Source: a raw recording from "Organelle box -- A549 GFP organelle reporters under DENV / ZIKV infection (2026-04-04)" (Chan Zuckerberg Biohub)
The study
Live A549 human lung adenocarcinoma cells, each well carrying one GFP-tagged organelle marker, were imaged in 3D every 6 hours on a spinning-disk confocal, in uninfected, Dengue-virus-infected and Zika-virus-infected wells. The collection allows organelle reporters to be compared across these conditions. For this marker there is one well per condition.

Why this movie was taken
It is one of nine fields from the uninfected control well, A1. Left panel: GFP-tagged LAMP1, a lysosome marker, as the archive's maximum projection, which may not span the full cell depth; gamma 0.7, fixed contrast, brightest parts can saturate. Right panel: meant for label-free phase, but this channel was not recorded in any of the five frames, so it is blank. Frames are at 0, 6, 12, 18 and 24 h after the first frame; filming began a few hours after virus was added to the infected wells. Scale 0.352 µm per pixel. There is no displayed nuclear or membrane channel and no correction for bleaching, drift or focus. Cells can move, divide or detach unseen between frames, and fields of one well may overlap.

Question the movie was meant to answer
Without virus, how do the distribution and brightness of the LAMP1 signal, and the cells carrying it, compare across 24 h?

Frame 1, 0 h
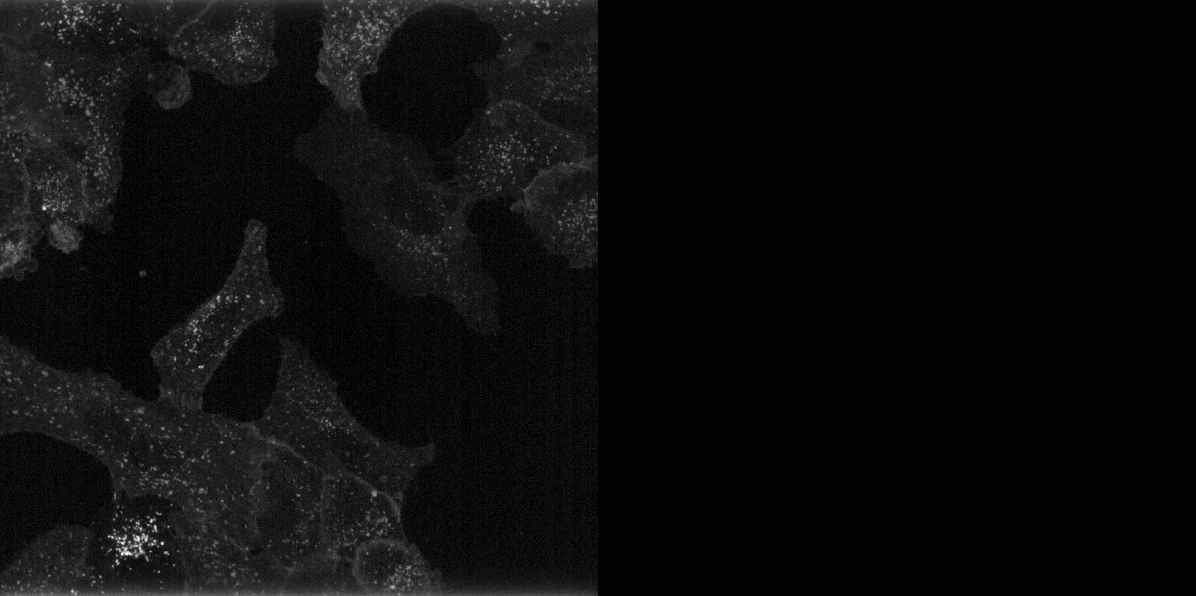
These A549 lung carcinoma cells carry GFP on LAMP1, a heavily glycosylated membrane protein of late endosomes and lysosomes. From other work, new LAMP1 leaves the Golgi and reaches lysosomes either directly or by way of the plasma membrane and endocytosis. Kinesin and dynein then move these organelles outward or toward the cell centre along microtubules, so their position reflects motor balance, nutrient state and cell shape. This uninfected well shows how much the pool varies without virus, the baseline for the Dengue and Zika wells.

At the start, the cells are subconfluent and mostly well spread, with open substrate between groups. Each holds many separate puncta, probably lysosomes and late endosomes. In the large elongated cell they are dispersed through the cytoplasm; in several others they gather in one region, probably near the nucleus. Fainter haze and outlined cell borders suggest some LAMP1 at the surface or in transit, which tagged-protein overexpression can increase.

The cells already differ strongly: one packs very bright puncta into a tight cluster within an almost unlabelled cell body, suggesting efficient delivery to lysosomes or a different expression level. A few small, rounded or blebbed bodies border the cell groups; they may be detaching or dying cells, but one frame cannot tell.

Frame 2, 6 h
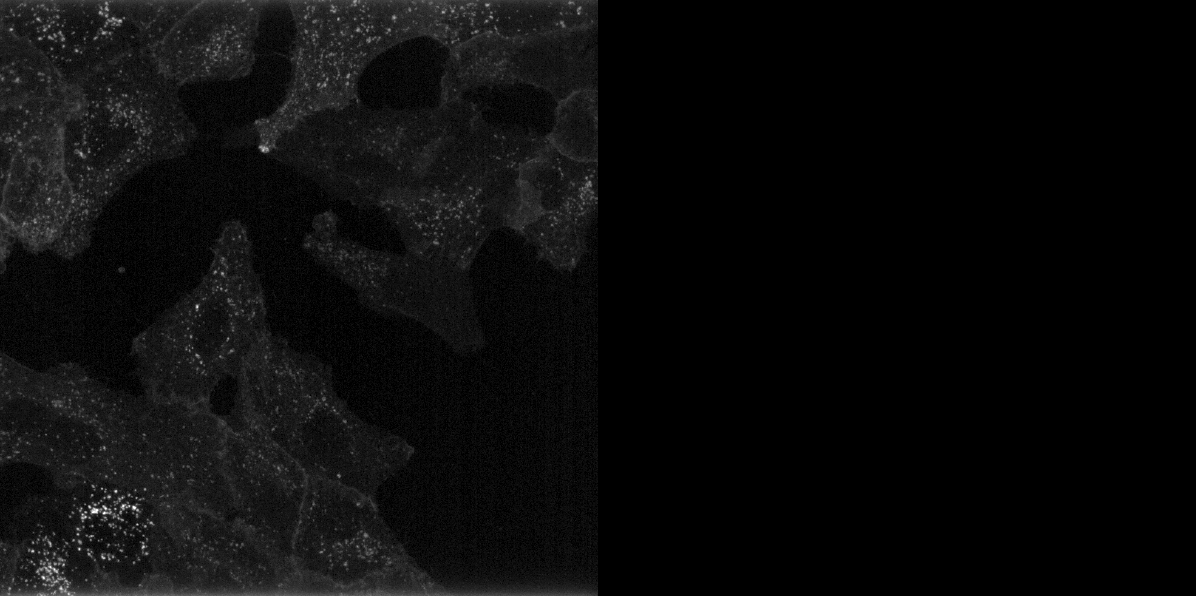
The cells keep spreading and migrating, and their lysosomes are rearranged as they do so. Cell sheets now cover much of the space between the upper groups, and the gap between the central cell and its lower neighbours has shrunk to a small hole. In the right-hand group, two equally pale cells, each with its own cluster of fine puncta, now lie where one large pale cell was, with a new gap between part of their edges; they are probably daughters, though no division was seen. As the central cell broadens, its LAMP1 puncta go from a band along one side to a loose ring around a dark oval, probably the nucleus. Motor-driven transport and a flatter shape could both contribute.

The brightest cell's compact cluster has opened into scattered puncta around a similar dark area, so its tight packing was not a fixed trait. A second very bright cell now lies beside it. The first cell has not lost the share of LAMP1 signal that a daughter would be expected to take, so arrival from beyond the field edge is more likely than division. Puncta in the large elongated cell look finer and dimmer but are about as numerous, which fits focus or bleaching better than lysosome loss.

At the upper-left group, two rounded bodies are no longer distinguishable and spread, puncta-bearing cells lie near their places, so respreading is likelier than detachment. The blebbed body has mostly shifted out of view at the field edge, so its fate is unknown.

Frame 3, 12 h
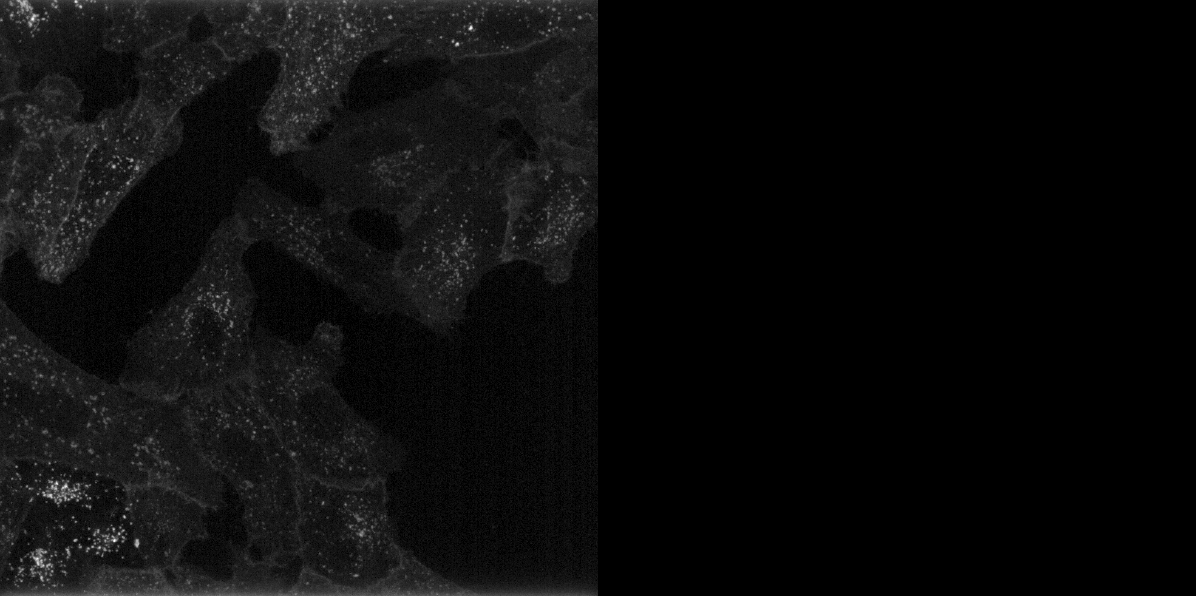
The cells are remodelling their contacts rather than steadily filling the space. The central cell and its lower neighbours have closed the small hole between them, and its tip now meets a cell reaching from the right-hand group. Meanwhile the thin bridge between the two upper groups has parted, and new gaps have opened in the upper-left and lower groups. Motile, loosely adherent carcinoma cells would probably behave this way.

Lysosomes have repositioned too. In the central cell, the loose ring has become a cap on one side of the probable nucleus, as if dynein-driven gathering near the microtubule-organizing centre now outweighs outward transport. At lower left the brightest puncta form three clusters where there were two groups. The two clusters nearest the former ring hold nearly equal LAMP1 signal and together about two-thirds of what the ring held. That fits a division sharing out the ring cell's lysosomes, with some signal lost to focus or bleaching, but arrival or one cell's split pool remain possible. Their surroundings remain nearly haze-free, suggesting a persistent difference in LAMP1 expression or sorting. Another compact bright cluster now lies at the upper-left edge of the field, where looser bright puncta lay before.

Puncta in the lower-left cells look coarser again, making lasting lysosome loss there less likely; focus may contribute.

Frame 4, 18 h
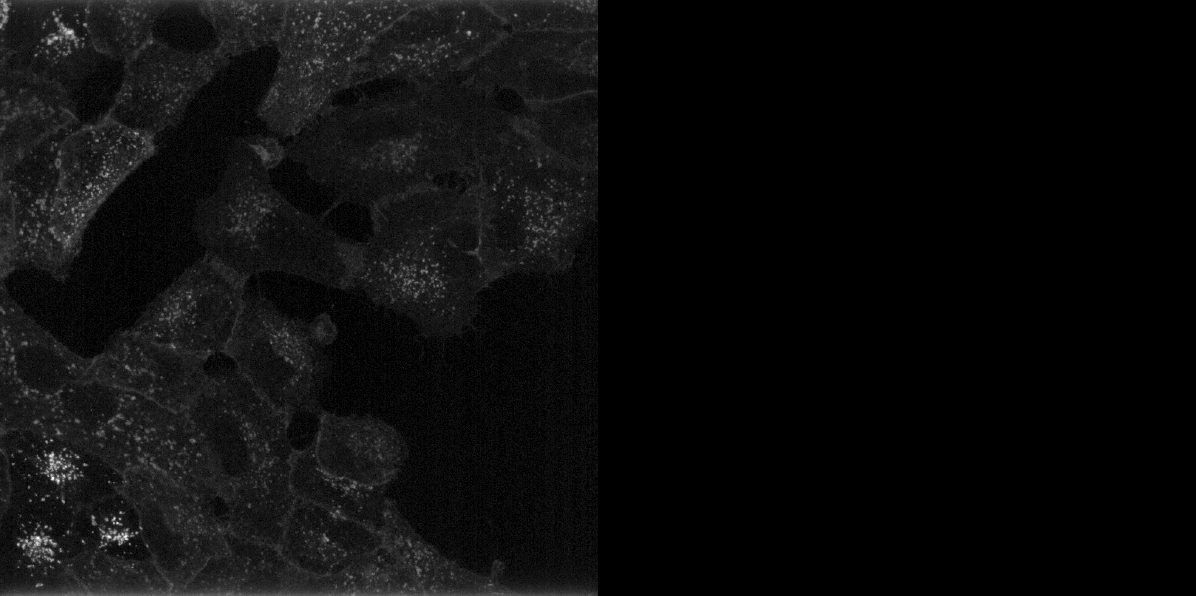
The cells are packing together more closely in the lower group while still rearranging their edges. The large gap near its base has shrunk to a remnant, more LAMP1-outlined borders are visible, and small new openings have appeared where cells meet. At the free edge of that group, a broad cell that had puncta on opposite sides of its probable nucleus has been replaced by two smaller neighbours with similarly fine puncta, one rounded and smooth-edged, with an opening between them. A division since the last frame is the likeliest cause, though crawling could also bring a new neighbour there. The cell reaching from the right-hand group has broadened, and its upper end now meets or nearly meets the upper group.

At lower left, two of the three brightest LAMP1 clusters have tightened, as expected if dynein-driven transport gathers lysosomes near the microtubule-organizing centre; the third keeps its spread but holds more signal. One cluster now sits in its own distinctly bordered, haze-poor cell body, making a single cell's split pool less likely. The central cell has narrowed, yet its puncta remain gathered on one side of the probable nucleus.

The lower-left cells retain coarse, dispersed puncta beside these compact clusters, so lysosome arrangement varies between uninfected neighbours sharing the same medium.

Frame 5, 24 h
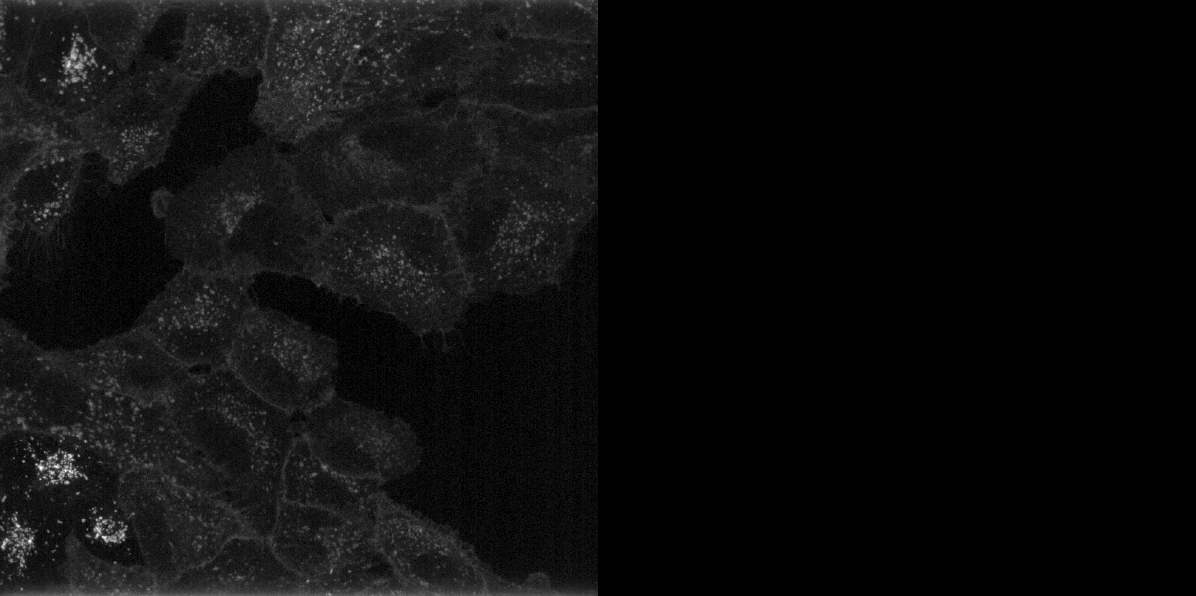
The cells are closing gaps in some places while withdrawing in another. The cell bridging the central cell and the right-hand group broadens, and the openings between it and the right-hand group shrink to slits, while the wide gap below it stays open. In the upper-left group, the elongated cell bordering the large gap no longer lines its edge. A more compact cell sits there instead, probably the same one or its neighbour, trailing fine strands over newly bare substrate. These are probably retraction fibres, the long thin membrane strands that migrating cells leave in their wake [PMC9786993], here as actomyosin pulls the cell edge in. Its LAMP1 puncta now border a dark oval, probably the nucleus, so retraction may have crowded lysosomes into less cytoplasm.

The upper-left bright cluster has become larger and holds more LAMP1 signal rather than tightening, and the uppermost of the three lower-left clusters does the same. All three persist in haze-poor cells, while many neighbours keep dispersed puncta. Across 24 h, these uninfected cells retain abundant LAMP1 puncta without an obvious field-wide shift toward clustering or dispersal. Perinuclear clustering or bright LAMP1 in a single cell would therefore be weak evidence of infection.

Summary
LAMP1 sits in the membranes of late endosomes and lysosomes. From other work, kinesin and dynein carry these organelles along microtubules, so their position follows motor balance, nutrient state [PMC9452499] and probably cell shape. At 0 h the subconfluent A549 cells held many puncta, dispersed in some cells and gathered in others. By 6 h the upper cells had spread over much open substrate, the central cell's puncta ringed its probable nucleus, and the brightest cluster had opened beside a second bright one. At 12 h the central cell's puncta formed a cap, three bright clusters were present at lower left, and cell contacts had both formed and parted. By 18 h the lower cells were more closely packed, probably partly through division, and two of those clusters were tighter. At 24 h the cell bridging the central and right-hand groups had broadened, closing most gaps between it and the right-hand group, while an upper-left cell had probably retracted. Lysosomes thus kept repositioning in a motile, increasingly crowded population. Large bare areas remained.

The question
The movie answers this partly. All five frames show abundant LAMP1 puncta, with dispersed and clustered patterns coexisting and no obvious field-wide shift to either. Individual cells do change: the brightest cluster opens between 0 and 6 h, and three compact clusters are seen by 12 h and persist through 24 h. Bright-punctum cells at lower left rise from one obvious example to three; arrival and then division could explain this. At upper left, bright puncta are present from 0 h, loose at first and compact from 12 h. Cells cover about half of the field at first and three-quarters at the end. The number of detectable puncta stays near 700 throughout, so they become sparser per covered area, and typical punctum brightness and haze show no lasting trend. Focus, bleaching and partial depth limit these measures, and six-hour gaps limit cell tracking. One field cannot represent the well or show a virus effect.

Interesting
1. Cells with the brightest puncta have little haze (0–24 h), roughly one-third to three-fifths of their neighbours'. Simple overexpression would usually add surface signal, so they may sort LAMP1 efficiently, or the puncta may be autofluorescent material in weakly expressing cells. Similar cells occur in another uninfected field and in fields of both infected wells, so the pattern is not specific to infection; its cause is unknown. Compare anti-GFP and surface LAMP1 staining with emission spectra and untagged cells.

2. Bright cells at lower left go from one to two to three by 12 h and stay neighbours. The second appears without loss of signal from the first, as if it arrived; the two clusters nearest the first cell at 12 h are nearly equal and together hold about two-thirds of its earlier signal, as if it divided. Daughters could inherit this lysosomal state. I have modest confidence, since no division was seen. Image every 10 minutes with a nuclear marker and trace lineages.

3. The compact upper-left cell at 24 h trails probable retraction fibres, and its puncta border a probable nucleus. Retraction may crowd lysosomes, or contact loss may alter transport. I am fairly confident of retraction, but not of its link to lysosomes. Track both live on micropatterns, with or without myosin or dynein inhibition.

